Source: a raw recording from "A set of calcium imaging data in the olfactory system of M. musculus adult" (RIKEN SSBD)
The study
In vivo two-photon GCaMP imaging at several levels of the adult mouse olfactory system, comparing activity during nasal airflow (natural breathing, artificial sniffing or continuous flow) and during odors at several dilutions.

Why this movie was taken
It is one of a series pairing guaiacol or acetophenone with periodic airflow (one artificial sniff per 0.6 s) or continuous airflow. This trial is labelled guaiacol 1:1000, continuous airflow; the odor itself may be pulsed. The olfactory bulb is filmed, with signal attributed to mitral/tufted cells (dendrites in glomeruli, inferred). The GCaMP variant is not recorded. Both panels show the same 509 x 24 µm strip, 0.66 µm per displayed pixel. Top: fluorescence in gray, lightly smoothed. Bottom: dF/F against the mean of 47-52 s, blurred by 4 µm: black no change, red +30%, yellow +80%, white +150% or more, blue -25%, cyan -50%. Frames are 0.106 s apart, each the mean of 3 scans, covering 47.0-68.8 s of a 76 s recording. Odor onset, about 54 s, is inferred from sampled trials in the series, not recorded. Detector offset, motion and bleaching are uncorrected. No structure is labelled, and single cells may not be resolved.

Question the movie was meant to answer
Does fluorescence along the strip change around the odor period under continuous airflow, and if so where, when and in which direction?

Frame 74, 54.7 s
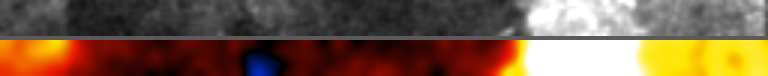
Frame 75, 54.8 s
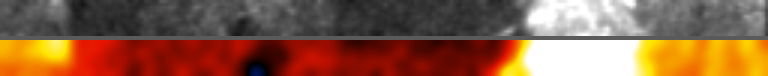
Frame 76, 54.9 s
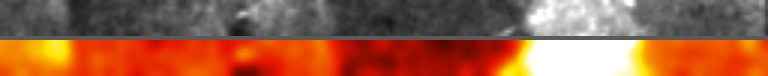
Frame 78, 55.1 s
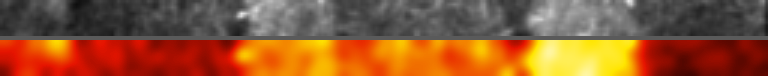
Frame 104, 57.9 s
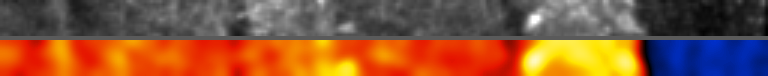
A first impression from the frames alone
First in, first out: compartments that guaiacol excites earliest are generally the earliest to become suppressed. Seen: the far-end compartment rises first (about 54.5 s), peaks once and is below baseline from about 55.5 s. The strongest compartment follows 0.1 s later, gives ten shrinking peaks and falls below baseline at about 60.5 s. The brightest resting stretch joins a few tenths of a second later and goes below baseline only at about 66 s. The third stretch ramps slowly and is still excited at the end. The opposite end fits poorly, since it starts early but only settles near baseline. Known: stronger or more sensitive receptor activation gives shorter latency, and strongly driven sensory neurons can adapt or enter depolarisation block. Guess: one sensitivity gradient sets both latency and collapse, so the suppressed glomeruli could be the most sensitive ones, driven past their working range, and not unrelated glomeruli inhibited from the side. The notes treat the suppressions separately and do not consider this.

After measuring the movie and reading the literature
Two early guaiacol responders fade; no general rule
In one strip of mouse olfactory bulb, the two spots that guaiacol excites earliest lose their response within the odor in all three guaiacol recordings, but timing does not predict fading in the other four spots or for a second odor, and the cause is untested.

The decisive tests are missing: no dilution series, no sensory-axon or glutamate imaging, one strip of six compartments. The one general test available, a second odor in the same compartments, came out against the rule.

The strip crosses six compartments, probably glomeruli, and all six movies show the same ones. Far-end compartment F and its neighbour E lose their guaiacol response within the odor in 3 of 3 guaiacol movies. Under continuous airflow F peaks at +307%, is below baseline within about 1.1 s and reaches -59%; E gives ten shrinking pulses. F leads by one frame in both movies where its onset can be measured; E ties with A at that resolution. Fixed borders, opposite signs next door and F's recovery rule out drift, focus or bleaching. Averaging three scans per frame means that finer order cannot be trusted.

The proposed rule does not extend further. The odor is a train of ten pulses lasting about 6 s. E's crossing sits at the end of that train in 133 and 134, and clearly within it only in 136. C and A exit seconds after the odor in 134. C is last in yet third out; D is fourth in and never out. Latency and exit correlate at 0.64, 0.58 and 0.22.

With acetophenone F again leads, by about a frame or less, yet keeps pulsing to the end of the odor in 3 of 3 movies. Its lead may belong to the glomerulus and not reflect guaiacol sensitivity.

What silences F is untested. In the single periodic guaiacol movie, F's airflow modulation falls from 0.45 to 0.013, stays near 0.03 after the odor and returns to 0.40; under acetophenone it persists. Strong B and D activity is not sufficient to silence F, since acetophenone drives them to +450 to +696% while F keeps pulsing. This favours adaptation or overdriving of F's own input. Against that, C also loses airflow modulation (0.27 to 0.05) without being early, E and A lose part of theirs, and F near its fluorescence floor exaggerates the fall. Inhibition within the glomerulus or from outside the strip remains a serious rival.

The nearest paper opened, PMC8059884, already shows the most sensitive glomerulus adapting more at high concentration while others facilitate, with suppression present in the glutamate input. PMC11908152 attributes weak output of sensitive glomeruli to bulb inhibition. The likely source paper was not readable.

This is a new example of a known kind. All that is left as possibly new is the near-loss and return of airflow-following in F, from one movie.

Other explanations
1. Circuit inhibition after initial excitation (within the glomerulus, or from glomeruli outside the strip): about 35%. For: delayed inhibition is standard; PMC11908152 explains weaker output of sensitive glomeruli this way; loss of airflow modulation in C and E as well as F suggests something shared. Against: B/D activity is not sufficient, and in 136 F stays low after E has gone below baseline (57.9 s). Glomeruli outside the strip are untested.

2. Guaiacol-specific receptor-level inhibition of resting and airflow-driven input: about 10%. For: F's airflow modulation nearly vanishes. Against: an initial +307% excitation needs a second process.

3. The ranking beyond F and E comes from odor offset, threshold and amplitude: about 85% for that part. E's crossing in 133/134 sits at the end of the train and n is at most 6.

4. Imaging artefact: under 3% for the loss of F and E. Averaging 3 scans per frame limits order to about 0.1 s, so sub-frame order is not resolved and could be an averaging product. Projection is not involved beyond compartment means. dF/F scaling and unsubtracted offset change size, not the sign of a crossing. The excerpt ends at 68.8 s and so cannot give exits for B and D. Fixed borders, opposite neighbouring signs and recovery of F argue against drift, focus and bleaching.

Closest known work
NEAREST, PMC8059884 (opened): glutamate imaging onto mouse mitral/tufted dendrites. Responses become highly adapting at higher concentration; a legend states that the most sensitive glomerulus shows increased adaptation at the higher concentration while others facilitate. Biphasic excitation-then-suppression occurs (3.5% of pairs) and calcium suppression is nearly always matched in glutamate. Same: strongly adapting beside facilitating glomeruli, probable input origin. Left as new: only the near-loss and return of airflow-following in a compartment first excited by the odor (1 movie), not seen in the passages read.

PMC11908152 (opened): non-monotonic output glomeruli are more sensitive (r=0.48). Differs: across concentrations, explicitly not rapid adaptation, attributed to bulb inhibition.

PMC12236928 (opened): more sensitive glomeruli respond earlier and later ones are suppressed; the opposite prediction for who is suppressed.

PMC7198493 (opened): depolarization-induced silencing of olfactory receptor neurons, mainly in OMP knockouts, including mechanical drive. Differs: single neurons, mutant.

PMC9352350 (opened): input sensitivity map; the passages returned had no guaiacol entry.

Lecoq 2009 (PMC6666444): not openable; its title, 'Peripheral adaptation codes for high odor concentration in glomeruli', is a close lead only. PMC4585128 (abstract opening only): habituation reflects reduced peripheral input.

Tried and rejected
- Rank law across compartments: rho 0.64, 0.58, 0.22 in the guaiacol movies; latency against late/early ratio 0.83, 0.83, -0.10.
- First-pass thresholds in periodic movies (including rho 0.99 in 136) were produced by the airflow rhythm and discarded; redone with a fitted airflow cycle.
- High latency-exit rho in acetophenone continuous movies (0.70, 0.82) not counted as support: excited compartments cross only at or after odor offset, with ties for those that never cross. Periodic acetophenone gives -0.30.
- My first reading that loss of airflow modulation was specific to F: rejected after a check (C, E and A also reduced).
- Resolving F before E below one frame: not possible.
- Saturation, bleaching and drift checked, not responsible.

